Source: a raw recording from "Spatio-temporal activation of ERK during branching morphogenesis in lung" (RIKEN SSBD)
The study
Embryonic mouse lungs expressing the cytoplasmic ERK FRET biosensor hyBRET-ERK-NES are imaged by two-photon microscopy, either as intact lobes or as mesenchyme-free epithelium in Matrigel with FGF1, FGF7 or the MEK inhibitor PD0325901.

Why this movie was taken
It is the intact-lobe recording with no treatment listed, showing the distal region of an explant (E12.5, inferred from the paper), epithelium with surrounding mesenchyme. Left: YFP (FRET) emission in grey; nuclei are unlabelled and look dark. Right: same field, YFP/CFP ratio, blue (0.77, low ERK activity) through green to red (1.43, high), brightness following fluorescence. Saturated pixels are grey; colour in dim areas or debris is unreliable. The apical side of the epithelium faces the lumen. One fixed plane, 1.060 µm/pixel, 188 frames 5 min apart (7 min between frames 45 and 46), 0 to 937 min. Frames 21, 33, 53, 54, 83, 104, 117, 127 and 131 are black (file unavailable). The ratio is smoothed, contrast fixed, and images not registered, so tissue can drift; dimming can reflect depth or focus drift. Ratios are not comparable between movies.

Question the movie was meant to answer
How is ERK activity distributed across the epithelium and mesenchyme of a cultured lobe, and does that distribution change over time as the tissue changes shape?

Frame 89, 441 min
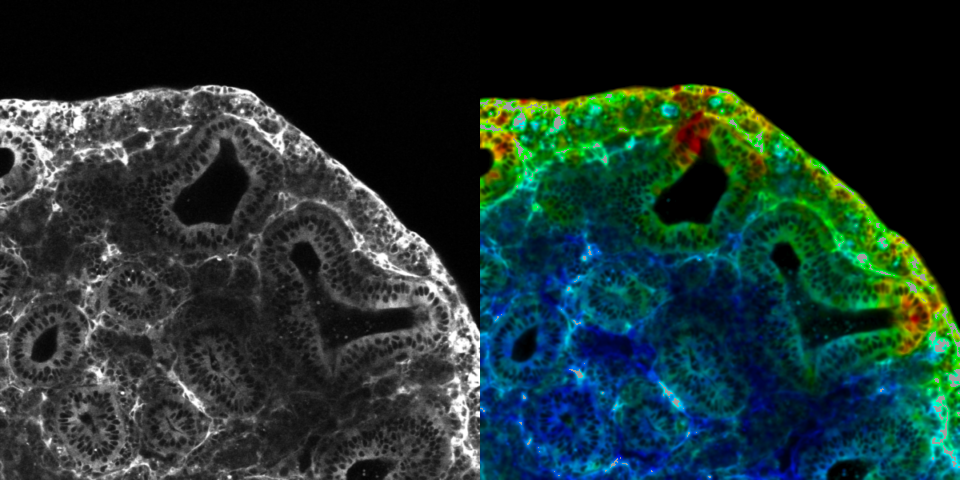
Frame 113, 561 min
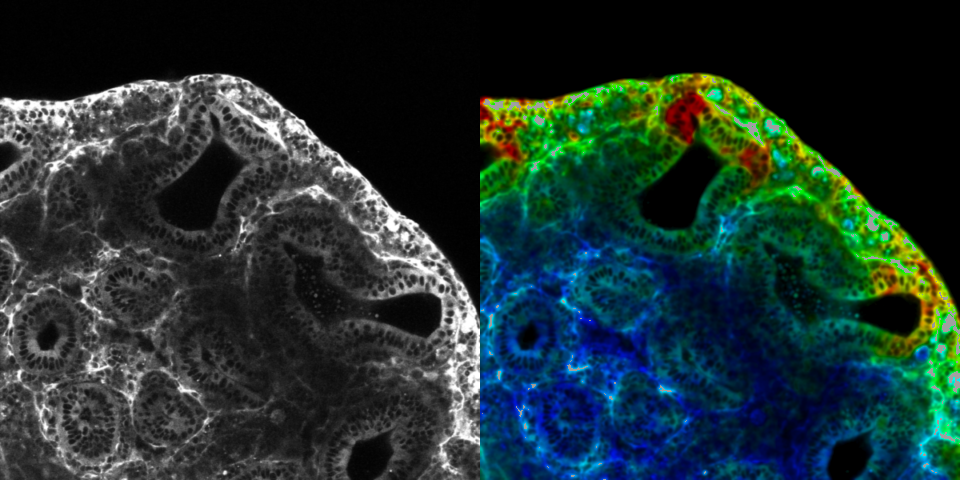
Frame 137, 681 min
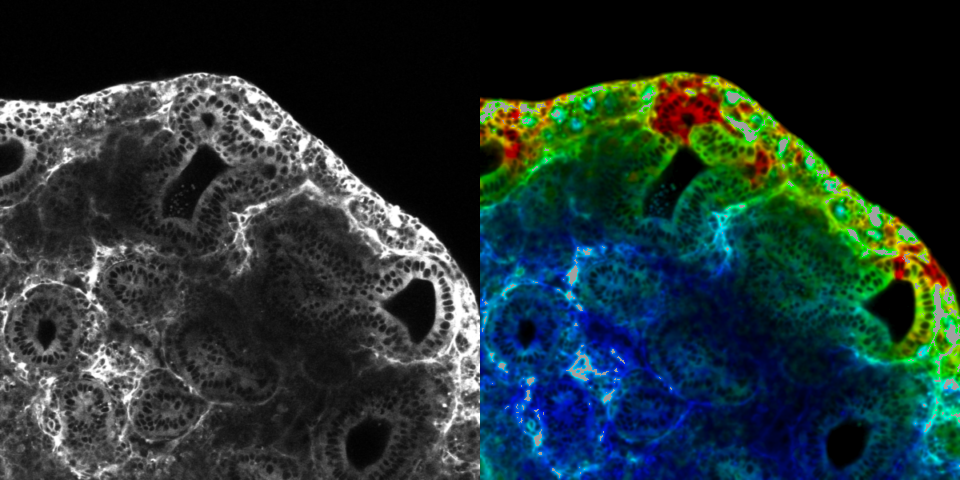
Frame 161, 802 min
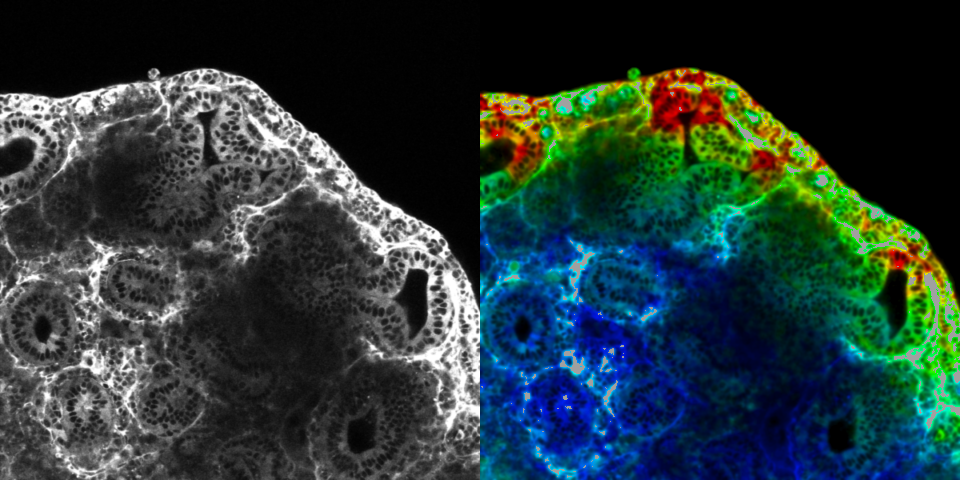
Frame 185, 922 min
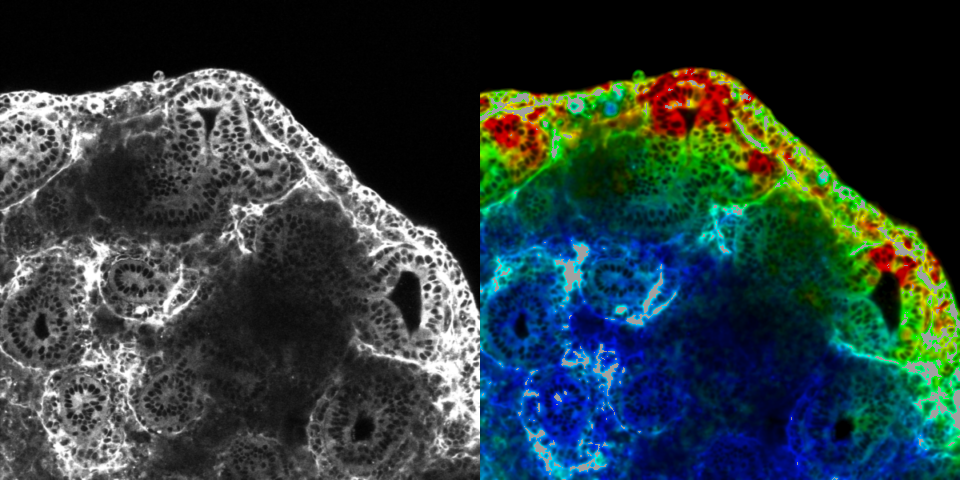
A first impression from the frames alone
Two separate active patches precede a visible side cavity. Frames: a second patch is distinct on the shoulder from about 340-360 min and strong by 481 min. A small cavity appears beside it only from about 661 min. Less active epithelium stays between the patches throughout. Inference: ERK may mark branch sites before shape is evident. The fixed plane drifts, so the cavity may have existed out of plane from the start.

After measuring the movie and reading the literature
ERK patch and lung side bud emerge together
In one growing mouse lung tube, a second patch of high ERK activity forms on a shoulder where a small side cavity is later seen, but the tube wall bends there as the patch builds, so the movie does not show that ERK activity comes before the change of shape.

The test that mattered most went against the reader's idea, or at least failed to support it. When onsets are fitted, ERK activity does not resolvably precede bending: its estimated lead is -25 to +80 min if an early pulse is included, and -25 to +30 min if it is not, with the sign reversing. This is one site in one tube. Proper tests, 3D imaging and local manipulation of ERK, cannot be done here.

The patch itself is real. As the upper tube grows, ERK activity concentrates at its pointed tip and, separately, on a shoulder facing the lobe edge. A few basal cells brighten at 362-372 min, the high pixels mostly fade, and a lasting patch builds from about 427-452 min to a ratio near 1.36 by 477 min, while the wall between stays near 1.2. An automatic sector gives the same sequence, though its mean barely changes because the patch is small. YFP brightness in the two regions is broadly similar. Display clipping limits measurement of the peak, and smoothing blurs its edges, but neither would create two lasting patches.

The separate cavity near 661 min is a poor clock. As it appears, the neck between two parts of the lumen closes in the section and later reopens, so the plane through the tissue probably changed, though local closure is possible. The main lumen gives an earlier sign at the same shoulder: its angle sharpens from about 145 degrees at 417 min to 121 at 457 and 99 at 587 min, and stacked nuclei at 457-522 min suggest an obliquely cut bud. A bud already present out of plane cannot be excluded.

A second tube does not repeat the claim. The right-hand tip broadens and acquires corners by about 562-602 min while ERK is still spread around it; strong ERK is confined to only 1 of 2 corners by 682 min. In the upper tube, an interior corner as sharp as the shoulder stays low in ERK. Curvature is therefore not sufficient; closeness to the lobe edge may matter, which is inference.

The best reading is a budding shoulder where ERK and shape rise together. The nearest paper opened, PMC11364422, reports curvature-linked ERK in mesenchyme-free lung epithelium; PMC6156511 shows higher p-ERK in bud tips than clefts. What remains new is a single timed example in an intact lobe. Cause and mechanism are untested, and the source paper could not be read.

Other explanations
1. ERK marks the site before bending (about 0.12). For: a few basal cells rise at 362-372 min, and the fit including them puts ERK onset at 352 against 417 min for the angle. Against: confidence interval includes zero; without the pulse the estimate reverses; discs were placed knowing the later site; the right tube shows no such order.
2. A pre-existing bud above or below the plane enters the section (about 0.35 as a contributor, overlapping the main explanation). For: stacked nuclei at 457-522 min; neck closure and reopening as the cavity appears; lumen area rises from about 1250 to 4400 px, which may be growth or plane change. A single plane cannot date it.
3. Colour or optical artefact (about 0.05). Against: patch and intervening tissue have broadly similar YFP at 427-677 min (55-90 v 69-120) and the difference lasts over 4 h in the measurements. Clipping hides its true size.
4. Isolated ERK-bright cells: round red cells occur elsewhere and could explain the first pulse, not the lasting patch.

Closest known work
Nearest: PMC11364422 (opened). FRET imaging of mesenchyme-free mouse lung epithelium with FGF10. Same: ERK higher where E12.5 epithelium is more curved. Differs: no mesenchyme, and curvature is compared with ERK at one time, not followed through bud initiation. 
PMC6156511 (opened): p-ERK1/2 higher in bud tips than clefts at E12.5. Same spatial pattern; differs in using fixed tissue for p-ERK, without order of ERK and shape. 
PMC9536751 (abstract only): focal FGF10 causes buckling and extra buds; abstract mentions no ERK imaging. 
PMC5954160 (abstract only): ERK-linked cleft formation in salivary gland. 
What is left as new: one timed example, in an intact lobe, of a second ERK patch arising separately from the tip patch.

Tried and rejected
Angular kymograph: invalid after about 500 min because segmentation switched objects. Fixed-threshold segmentation leaked in many frames, and its curvature peak at 352 min is an error; replaced in a check, which still fails around 597-617 min. Frame correlation did not single out a plane jump at 657 min; low values also occur across black-frame gaps. In a check the broad shoulder sector mean barely exceeded the intermediate region, because the patch is small. Lag correlation of smoothed changes peaked with angle leading by 15-25 min (0.72 and 0.62 at lags -3 and -5, but -0.48 at zero lag): too noisy to use, yet not in favour of ERK first. Second events: right tube used as above; left upper bud enters the plane at the image edge and cannot be dated. Basal outline was judged by eye only. 3D shape and perturbation tests cannot be run on these files.

